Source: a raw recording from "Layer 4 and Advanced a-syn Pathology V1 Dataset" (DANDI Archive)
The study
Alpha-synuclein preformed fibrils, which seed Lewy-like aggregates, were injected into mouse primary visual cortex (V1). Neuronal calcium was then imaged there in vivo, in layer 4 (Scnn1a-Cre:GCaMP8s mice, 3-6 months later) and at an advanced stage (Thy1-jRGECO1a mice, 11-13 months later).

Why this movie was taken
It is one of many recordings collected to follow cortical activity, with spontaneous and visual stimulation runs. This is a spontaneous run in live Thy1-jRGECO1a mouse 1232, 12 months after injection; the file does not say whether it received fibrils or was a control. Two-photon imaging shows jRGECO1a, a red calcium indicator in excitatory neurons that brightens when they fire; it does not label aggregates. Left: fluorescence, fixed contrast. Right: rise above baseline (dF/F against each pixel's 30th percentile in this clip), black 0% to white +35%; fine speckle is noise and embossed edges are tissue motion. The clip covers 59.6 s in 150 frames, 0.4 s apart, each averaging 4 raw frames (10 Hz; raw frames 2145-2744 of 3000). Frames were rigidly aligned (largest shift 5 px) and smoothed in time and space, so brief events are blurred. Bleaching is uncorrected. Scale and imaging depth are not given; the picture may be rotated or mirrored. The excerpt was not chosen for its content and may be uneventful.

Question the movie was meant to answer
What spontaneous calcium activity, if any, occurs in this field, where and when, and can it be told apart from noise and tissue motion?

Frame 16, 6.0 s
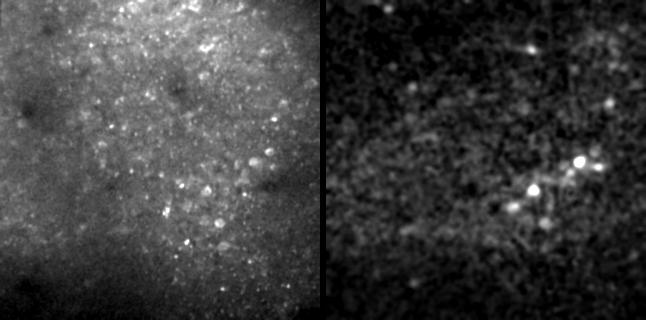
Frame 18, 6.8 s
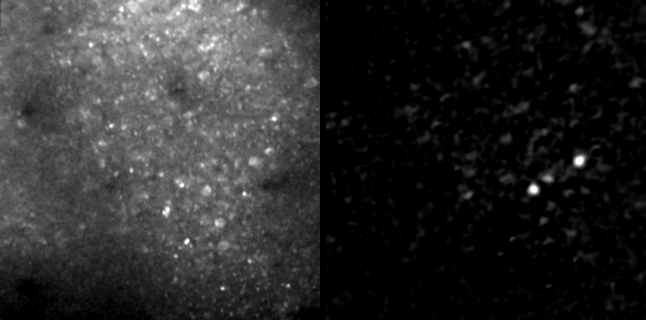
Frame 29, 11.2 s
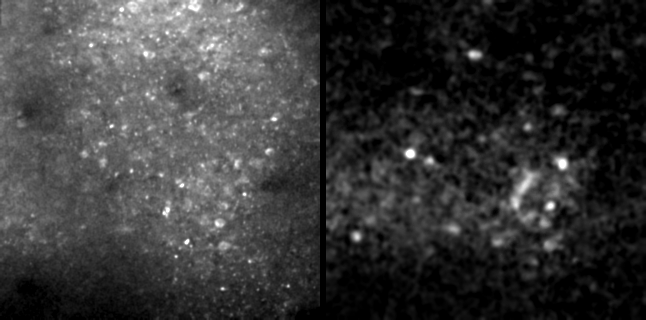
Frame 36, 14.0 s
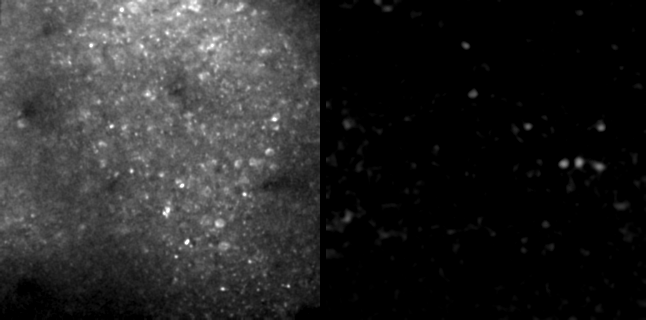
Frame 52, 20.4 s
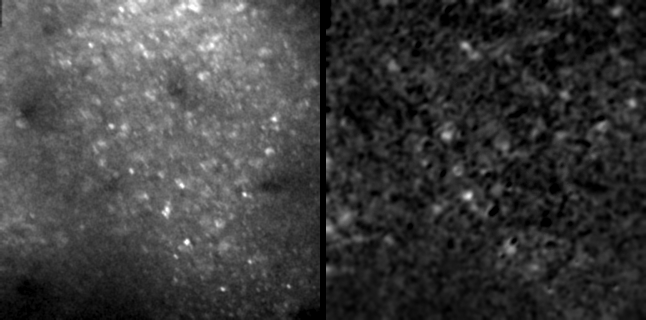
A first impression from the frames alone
Spontaneous bouts seem paced at roughly 6.5-7 s, with neuropil lulls on a similar interval. Seen: distinct activity episodes fall near 6.0, 13.6, 20.4 (movement plus neuropil rebound), 27.2, 34.0, 40.8, 47.2 and 54.4 s, so successive gaps are about 6.4-7.6 s, although the active cells differ between episodes. The noted field-wide neuropil lulls (14.0, 19.2, 25.6, 32.8, 45.6, 58.8 s) are 5.2-7.2 s apart or about twice that, with dim frames also near 38-40.8 and 52.0 s. The notes treat each bout and lull separately and do not consider a pacemaker. Inference: an infraslow (about 0.15 Hz) excitability or arousal cycle could gate when bouts occur while local circuits decide which cells join. Against it: the 11.2, 31.2 and 58.4 s episodes and the 48.8 s dim frame do not fit, only about eight cycles are available, and the times were picked after viewing.

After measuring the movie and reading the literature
Seven-second rhythm of cortical bouts not shown
Bursts of neuron activity that seemed to come every 7 seconds show no reliable beat when every frame of this one-minute clip is measured, and such a list can be picked from shuffled activity more than half the time, although the six brief field-wide dips in background calcium signal are real.

The decisive tests, the full 3000-frame run and pupil or running records, could not be made; this is one 60 s excerpt of about nine possible cycles. The first reader proposed that spontaneous bouts are paced every 6.5-7 s, with matching neuropil lulls. I measured bouts and lulls separately on all 150 frames.

The lulls are real. Background calcium fluorescence falls 5-9% across the field for about a second, six times, and fewer cells than average are active in 6 of 6, with more activity 1-2 s later. The drop scales with brightness, yet contrast of stable bright spots does not fall with it (+0.2% against -8.4%), which argues against laser gain; one regression pointed the other way (slope 0.88). Similar lulls occur in all six movies, with cells below average in 32 of 36, though significantly in only 3 of 6 movies. What causes them is untested.

The paced bouts are not supported. Three of the five largest cell-count peaks are missing from the reader's list, the listed 40.8 s has one active cell, and 20.4 s coincides with a focus disturbance. The 17 detected bouts show no locking at 6-7.6 s (p 0.89), and the eight most active moments, picked blind, are irregular (CV 0.50). Selection explains the list: when the trace is cut up and shuffled, a chain of active stills 6.4-7.6 s apart as long as the real one can be picked in 58% of trials. The stills themselves are about 1.7 s apart and every fourth lies on a 6.8 s grid, where 6 of 8 listed times fall exactly. That the grid shaped the choice is inferred.

Evidence against my reading remains in the neuropil. Power near 0.15 Hz exceeds noise models in the band already chosen (p 0.008-0.038), and the strongest troughs fit 6.45 s (p 0.003 in band, 0.052 over all periods). Searching all frequencies or lags gives p 0.4-0.6. The same mouse's other run is borderline; two other mice show nothing significant.

The method finds rhythms: both grating movies show a 4.0 s neuropil cycle, probably the stimulus, and an injected one-SD 6.7 s rhythm is found 97% of the time, a half-SD one only 40%. The cell count is weaker, having missed the 4 s cycle.

The nearest known result opened is pupil-linked noradrenergic activity at 0.03-0.4 Hz in V1; isoflurane slow waves near 0.1 Hz are another. No source paper was found, and without a pathology label nothing here bears on fibrils. Nothing new is established.

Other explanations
1) A true ~0.15 Hz neuropil or arousal cycle (about 10% likely). For: band p 0.008-0.038, strong troughs p 0.003 in band, same mouse's other run borderline. Against: band chosen on the same data; search-corrected p 0.05-0.6; not significant in two other mice; main-clip power stronger in the first half. An injected 6.7 s rhythm with 10% cycle jitter is detected in 97% of trials at 1 SD, 71% at 0.7 SD, 40% at 0.5 SD: a strong rhythm would show, a weak one could be missed. 2) Slow-wave or light-anaesthesia down states as the cause of the lulls (about 20%). For: fewer active cells, neuropil skew -0.69, more activity afterwards. Against: continuous, local activity between lulls; state unrecorded. 3) Laser/detector gain or stray light as the cause of the lulls (under 10% here). Against: spot contrast unchanged, +0.2% v -8.4%; stray light would not scale with brightness. For: uniform fractional drop; the slope of 0.88 in the focus-term regression; the control is weaker in 697, where 3 of 6 lulls include a spot-contrast fall. 4) Motion or focus: 20.4 s is contaminated (spot contrast -29%), so that bout is at least partly focus; lulls have ordinary registration speed, and shifts show no 6-7 s peak. 5) Vasomotion: ~1 s uniform drops are too abrupt (inference); vessel diameter not measured.

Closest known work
Nearest: PMC5105162 (opened in passages): noradrenergic axon activity in mouse V1 coherent with pupil at 0.03-0.4 Hz in wakefulness. Same: area and timescale. Differs: axons, pupil measured, no fixed 6.8 s pacemaker in the passages read. PMC9722264 (opened in passages): persistent versus slow-wave cortical states; isoflurane tuned to slow waves near 0.1 Hz with silent periods between. Same: global silent gaps at a similar timescale. Differs: anaesthetised, large waves. PMC8643497 (opened in passages): two-photon calcium imaging in awake mice 9 months after striatal PFF; more spontaneous activity and whisking-related synchrony in S1. Differs: S1, no 6-7 s pacing in the passages read. PMC6181368 (opened in passages): jRGECO1a accumulates in lysosomes, a plausible source of the fixed spots. PMC11023696 (not opened; abstract): vasomotion entrained by visual stimuli at 0.25 Hz, a possible contributor to the 4 s grating rhythm. Left as new: nothing established.

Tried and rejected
A check returned no output; rerun as 13. Phase-randomised surrogates preserve the spectrum and cannot test a peak, so AR nulls were used. Rayleigh tests on the reader's own bouts (p<0.001), on bouts with the misfits added (p 0.012 in band) and on the lulls with 38-40.8 and 52 s added (p 0.018) are circular, since times were picked after viewing. A rounded still grid did not match the shown frames; the floor version did. Processing: 1-2-1 smoothing and 4-frame averaging blur events over ~1 s but create no 6-7 s period; right-panel baseline and clipping were avoided by using the left panel; the 60 s excerpt allows only ~9 cycles, so neither a weak rhythm nor a chance clustering can be settled. Full runs, pupil, breathing and vessel diameter were unavailable or not measured.

